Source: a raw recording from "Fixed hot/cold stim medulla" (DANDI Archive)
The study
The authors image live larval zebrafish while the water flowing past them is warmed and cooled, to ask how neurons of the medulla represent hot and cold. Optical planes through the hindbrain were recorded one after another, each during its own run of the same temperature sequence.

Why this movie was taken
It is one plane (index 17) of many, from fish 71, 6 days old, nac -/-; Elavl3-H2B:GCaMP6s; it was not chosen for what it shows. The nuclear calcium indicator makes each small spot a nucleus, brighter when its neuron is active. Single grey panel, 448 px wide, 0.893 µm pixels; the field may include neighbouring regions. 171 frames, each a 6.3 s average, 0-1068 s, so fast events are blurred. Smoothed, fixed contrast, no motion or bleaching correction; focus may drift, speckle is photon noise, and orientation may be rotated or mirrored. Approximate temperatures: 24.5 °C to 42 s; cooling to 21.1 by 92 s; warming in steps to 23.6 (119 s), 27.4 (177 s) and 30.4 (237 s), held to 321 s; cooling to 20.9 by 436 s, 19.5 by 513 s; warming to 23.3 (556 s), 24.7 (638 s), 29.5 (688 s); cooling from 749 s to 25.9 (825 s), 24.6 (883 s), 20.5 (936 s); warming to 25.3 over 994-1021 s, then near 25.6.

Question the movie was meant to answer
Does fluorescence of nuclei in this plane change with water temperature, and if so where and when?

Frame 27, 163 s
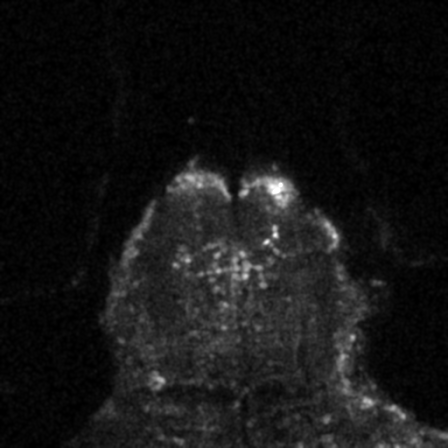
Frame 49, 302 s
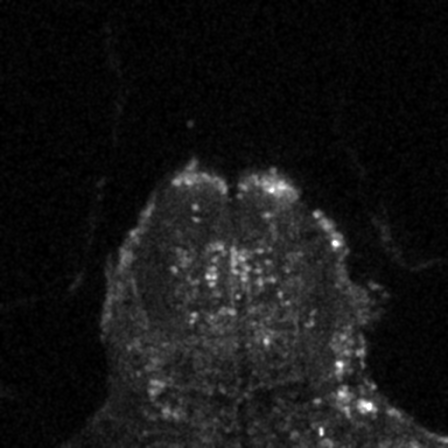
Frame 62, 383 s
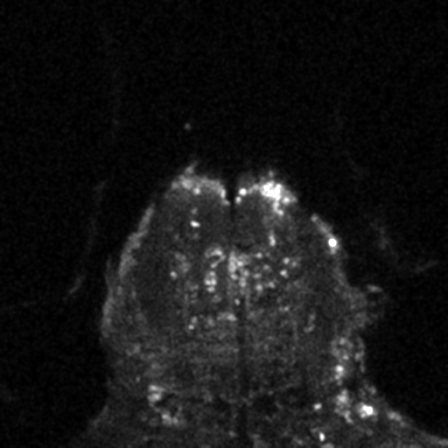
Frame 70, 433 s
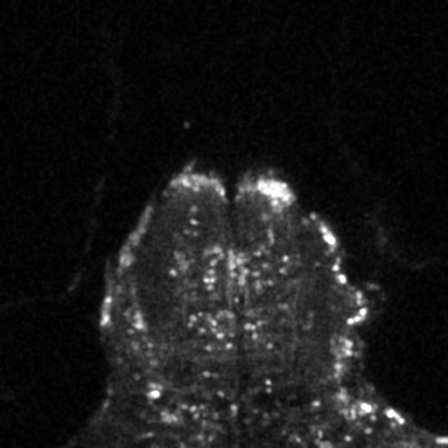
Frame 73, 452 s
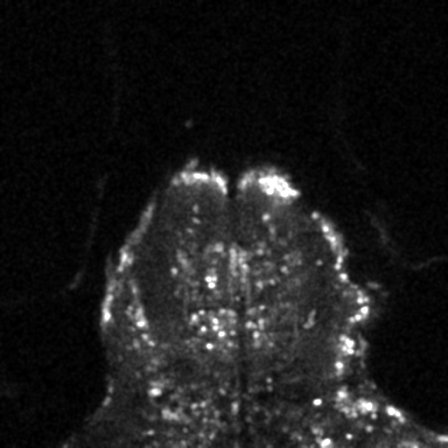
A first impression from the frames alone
A one-sided neuron starts its cooling flares at about the same falling temperature, near 23 °C, in all three cooling phases. Frames and notes: the nucleus becomes very bright at 63, 408 and 905 s (already rising at 898 s). Straight-line interpolation of the listed temperatures puts these at about 23.1, 23.2 and 22.9 °C, although cooling began from different temperatures (24.5, 30.4, 24.6 °C) and about 21, 87 and 22 s earlier. Delay from cooling onset therefore does not explain the timing; a falling-temperature threshold with adaptation would. The neuron then drops to modest levels in steady cold (961-999 s), so it is not a plain cold thermometer. Counter-evidence: it also rose at constant 24.5 °C (31 s) and flared again at 440 s, so the coincidence may be a shared burst made likelier by cold. No similarly bright mirror nucleus is seen at 88, 905 or 936 s, although the field bursts are bilateral.

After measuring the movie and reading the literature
Neuron flares twice per strong cooling, near 23 °C
One bright brain cell in a larval zebrafish lit up twice in each of three cooling episodes, first near 23 °C, and faded in steady cold, but four of these six flares came together with wider bursts of brain activity, so a private temperature threshold is not shown.

What counts against the stronger reading comes first. No tail recording exists, ramps were not repeated at several rates, and this is one neuron in three ramps. Temperature gating of bursts reaches only p about 0.06-0.07 (computed), and the common onset temperature repeats in none of three sister planes.

The nucleus itself is real. After local registration it jumps from a quiet baseline to saturation at 63, 408 and 905 s, at interpolated 23.1, 23.2 and 22.9 °C, equal within about one frame. Cooling began 21, 87 and 22 s earlier and from different temperatures, so neither elapsed time nor total drop sets the moment. Focus was steady then and one compact nucleus lights up.

Measurement adds that all three strong coolings hold two flares, the second at 82, 440 and 930 s, 21.8 to 20.8 °C. Six of seven large rises fall in the 19 frames that were both falling and below 23.6 °C; the exception is a half-size rise at 31 s in steady 24.5 °C. None of 31 falling-warm frames was bright, and the cell fades when cold is held.

A private threshold near 23 °C is not established. Other nuclei start in the same or adjacent frames, and four of six ramp rises coincide with frames in which unusually many cells rise. That tie survives among cold-falling frames alone (p 0.035). Three onsets this tight have a chance of 1 to 5% before allowing for 252 nuclei, and time since passing the starting temperature fits almost as well. Yet bursts are not everything: large ones at 452, 478 and 616 s brought no flare, while rises at 82 and 408 s met no large burst. I infer that cold plus cooling makes this cell likelier to join bursts; cause and link to movement are untested.

Averaging over 6.3 s cannot create flares confined to one nucleus. It can make onsets look up to about half a degree closer than they were, and it hides whether the cell leads or follows the burst. Saturation hides peak size, and temperatures are straight-line interpolations. Each frame is one optical plane, not a projection.

Cells preferring falling cold exceed a circular-shift null in both other fish (11/227, 17/432) but not in this fish's three sister planes. One-sidedness is a single-plane fact.

No paper is linked and searches found none. The nearest work I opened, on fly cold neurons that burst during temperature drops, and mouse cold fibres with thresholds, make this a new central example of a known kind.

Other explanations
1. Cell-intrinsic falling threshold near 23 °C with adaptation. For: three onsets within 0.27 °C; chance 1.3% for random onsets over 24.5-20.9 °C, 5% at the 0.5 °C resolution, uncorrected for 252 nuclei; the 408 s onset met only a weak burst. Delay from ramp start (21, 87, 22 s) and total drop (about 1.4, 7.2, 1.7 °C) do not fit. Against: nucleus (324,140) has the same three onset frames, (437,211) and (417,373) lie within a frame or so; second flares at 21-22 °C are unexplained; time since passing 24.45 °C (20, 15, 20 s) fits almost as well. About 25%.
2. Population or motor bursts made commoner by cold, with no thermal gating of this cell. For: shared bursts; gating p only 0.06-0.07; half-rise with the warm 31 s burst. Against: no flare at 452, 478 and 616 s; rises at 82 and 408 s without a large burst. No tail data. About 20%.
3. Motion, focus, or processing artefact. Against: compact single nucleus, steady focus, shifts about 1 px or less per frame at onsets. About 3%.
4. Direct temperature effect on GCaMP. Against: abrupt, confined to one nucleus against its ring, fades while still cold. Under 2%.

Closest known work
Nearest opened: PMC10572325 (opened), Drosophila larval CIII cold neurons: bursts cluster in the temperature drop and give way to adapting spikes at steady cold. Same: discrete bursts on cooling, adaptation. Differs: peripheral insect nociceptor. Left as new: a zebrafish hindbrain cell with paired flares, shared with the population, in three ramps from two starting temperatures.
PMC5492152 (opened): mouse skin cold fibres with thresholds (class means about 18-25 °C) and dynamic and static responses. Same: threshold plus dynamic component. Differs: peripheral mammalian fibres.
PMC13171105 (opened): mouse cold-selective lamina I projection neurons. Same: central cold-only cells. Differs: no slow ramps from several temperatures in the passages read.
PMC13121368 (opened): zebrafish activity map; passages returned were not about cold.
PMC4591370 (abstract only): cold-terminal model firing transiently on cooling.
PMC6134141 (abstract only): motor-related hindbrain activity in larval zebrafish, relevant to the burst rival.

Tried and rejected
- Focus or motion artefact: rejected for the cooling phases. At 609 s focus returned abruptly, so that small rise is not interpretable.
- Cell-by-cell stable onset temperatures in this plane: threshold 0.12, 14 nuclei, median spread 2.1 against 1.83 °C shuffled (p 0.86); threshold 0.2, 6 nuclei, 1.29 against 2.06 (p 0.018). Threshold-dependent and weak.
- Same test in five other movies: p 0.07 to 0.91.
- My first draft said the cooling class appears in 5 of 5 other movies. A circular-shift null withdrew that: it exceeds chance in the 2 other fish only, not in 3 sister planes.
- Same neuron in sister planes: none correlated at the site.
- Mirror partner: none in this plane, but one depth and a tilted brain, so laterality is not established.
- Swimming: no tail data; jitter is a weak proxy.
- Source paper: not found.

